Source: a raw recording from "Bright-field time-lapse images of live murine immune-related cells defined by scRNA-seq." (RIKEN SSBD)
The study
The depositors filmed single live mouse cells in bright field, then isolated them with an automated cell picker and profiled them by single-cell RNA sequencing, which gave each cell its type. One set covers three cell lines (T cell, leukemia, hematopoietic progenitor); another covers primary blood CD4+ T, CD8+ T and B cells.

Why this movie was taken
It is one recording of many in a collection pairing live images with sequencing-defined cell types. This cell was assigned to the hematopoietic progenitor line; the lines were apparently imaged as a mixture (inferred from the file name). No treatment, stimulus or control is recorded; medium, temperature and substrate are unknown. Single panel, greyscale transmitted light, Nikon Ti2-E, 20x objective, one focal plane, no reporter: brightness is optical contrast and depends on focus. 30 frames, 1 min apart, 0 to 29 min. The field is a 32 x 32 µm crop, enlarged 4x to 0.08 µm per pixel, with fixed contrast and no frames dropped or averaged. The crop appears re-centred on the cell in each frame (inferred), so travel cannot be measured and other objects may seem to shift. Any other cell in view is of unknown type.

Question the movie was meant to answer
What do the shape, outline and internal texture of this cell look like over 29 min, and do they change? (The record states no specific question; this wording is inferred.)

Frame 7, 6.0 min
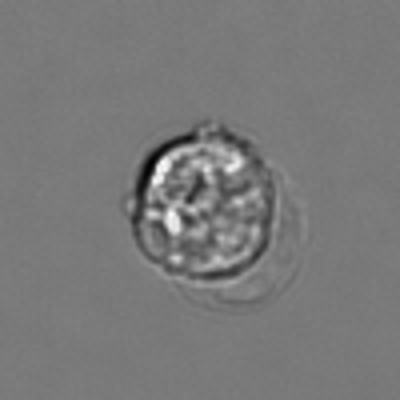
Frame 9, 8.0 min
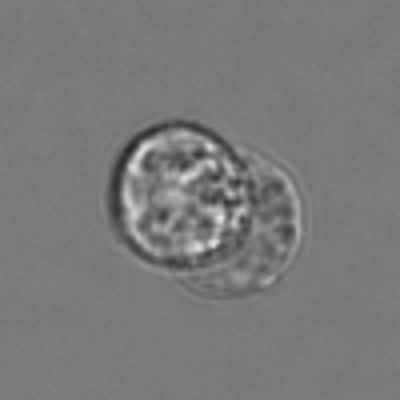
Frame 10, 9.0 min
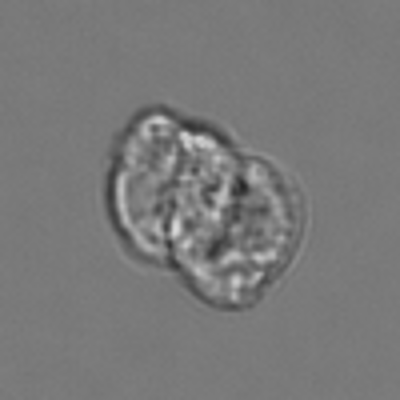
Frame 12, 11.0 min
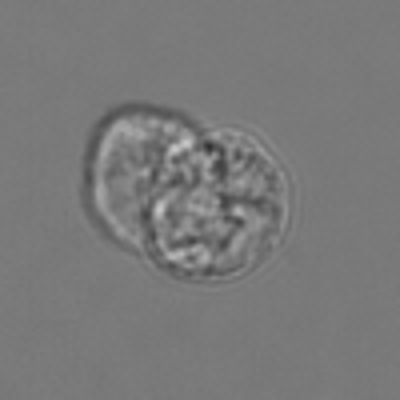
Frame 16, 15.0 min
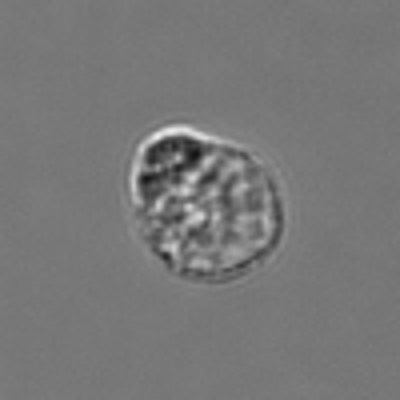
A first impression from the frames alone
The tracked crop appears to pass from one cell to another, so the label may not describe the first part of the movie. Seen: the crop is centred on the first cell up to about 7 min, on the two-cell composite at about 8-11 min, and on the newcomer by 12-13 min. The first cell then fades and is gone at 14 min. Inference: automatic centring followed the visible object rather than a fixed cell. The early and late shapes would then belong to two individuals, possibly from different lines because the lines were apparently imaged as a mixture. This matters for any classifier that pairs image sequences with transcriptomes, and other recordings in the collection could hold similar silent swaps.

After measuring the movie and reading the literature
Tracked crop shifts between two round bodies
In one of six movies the automatic crop starts centred on one round body and ends on another that overlaps and travels with it, so the single cell-type label may not cover all frames, though one cell refilling a front lobe is not excluded.

The two tests that would settle this came out unhelpful or against it, so they come first. If two transparent cells overlap, both hidden outlines should show. With circles placed from outer arcs only, one hidden arc is clear in 4 of 8 event frames, but similar scores turn up in one-body frames and in lobed single cells. If the first body fades by going out of focus, its rim should widen; its depth falls from 103 to 8 grey levels with no widening. The raw field, tracking coordinates and identity of the picked cell are not available.

What is seen is firm. In this one movie of six, the crop is centred on an upper-left body at 6-7 min, on the composite at 8-9 min and on a lower-right body by 11-13 min. Both bodies have a radius near 6.1 um, and their order along the direction of travel never changes in frames 7-14. The first reader's description of the frames therefore holds.

A static background pattern allows the removed travel to be recovered in 26 of 29 steps. The crop moves at about 20-25 um/min along a nearly constant heading, slower at 4-7 min. In the six registered steps of the event, the two bodies keep the same speed to within 1.3 um/min over about 118 um, 3.7-5.6 um apart. So the newcomer is not an independent passer-by, and the first body is not left behind while it fades. The step from 8 to 9 min could not be registered.

Two explanations remain. In the first (about 60%), two equal cells travel together at different heights and the centring passes from one to the other. Equal rigid radii and equal speeds favour it. In the second (about 30%), a single cell forms a clear lobe at its front and its contents move in: the front body gains texture as the rear loses it, the rear rim fades without blurring, and path and heading continue unchanged. The difference decides whether the label problem exists at all.

The stated consequence is therefore untested. A wrong label for the early frames is not shown: even with two cells, both could be the same line. Re-centring produces the apparent shift, but enlargement or display scaling cannot add a 12 um body.

No handover was seen in the sampled frames of five other movies, so its frequency is unknown. The record is silent, and the probable paper, Jin et al. 2023, could not be opened. Identity swaps among motile lymphocytes are a known tracking failure (PMC11809811). What remains is a quality warning for one file.

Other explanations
1) One cell throughout: a clear leading lobe forms at the front, contents move into it, and the old body empties and fades. About 30%. For: B lies on the travel side, starts faint and gains texture (SD 7.4 to 23.9) while A loses it (57.7 to 4.6); A's rim fades without widening; path and heading are continuous; frame 15 has a small rear lobe; the hidden-arc test does not separate two cells from one lobed cell. Against: two bodies of equal radius about 6.1 um; the rear body keeps full speed over about 118 um and is not drawn in, though circle fits are coarse (0.4 um grid).

2) The two cells exchanged places at 8-9 min, so the late cell is the original. About 5%. For: three-lobed frame 10, step 8 to 9 unregistered. Against: offset 3.7 to 4.3 um in the same quadrant.

3) Division. About 2%. Against: size is the same before and after; no furrow or division figure seen.

4) Optical ghost, codec blending, splice, display scaling or enlargement. Below 3%. Against: A and B textures change in opposite directions, the offset changes, none of five other movies shows it. The 4x enlargement limits detail but cannot add a 12 um body. Re-centring does produce the apparent shift of each body in the frame, and is what the finding is about.

5) The original was simply left behind. Against for 6-13 min: equal speeds. Possible at 13-14 min (a stopped cell would be at x = -73 px).

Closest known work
PMC11809811 DeepKymoTracker (passages read) is the nearest opened. Same: motile lymphocytes at low frame rate are prone to misidentification, and one identity swap can corrupt later inference. Differs: lineage trees, not image-transcriptome labels. Left as new: only this one file-level example.

PMC11081631 (passages read): likely the same platform, RPE cells; the passages returned do not discuss swaps.

PMC13106940 Tui (abstract only): identity switching as a tracker failure mode.

PMC11520405 PostFocus (abstract only): immune cells moving over 10 um/min go out of focus in label-free movies.

PMC5034794 (abstract only): sample mislabelling in transcriptomics; not image crops.

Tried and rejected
- My earlier reading that A's rim broadens and softens: not supported; half-depth width is flat at 0.72-0.88 um.
- 'Two near-complete outlines' as proof of two cells: the free circle fit gives coverage 0.89 and 0.86 in frame 12, against a best second-circle score of 0.27 in nine one-body frames. But with circles fixed on outer arcs the hidden-arc test is inconclusive.
- Second-circle score with both rim polarities: not specific; lobed single cells reach 0.63 against 0.46 here.
- Area as a swap detector: other single cells reach 211-212 um2.
- Registration of 8 to 9, 23 to 24, and two-frame lags across the event: at null level.
- The faint right rim in frames 4-6 may be partly optical asymmetry, since plate10_81 shows a similar rim; B is secure only from frame 7.
- Debris leaves the crop within one step, so it cannot be used as a marker.

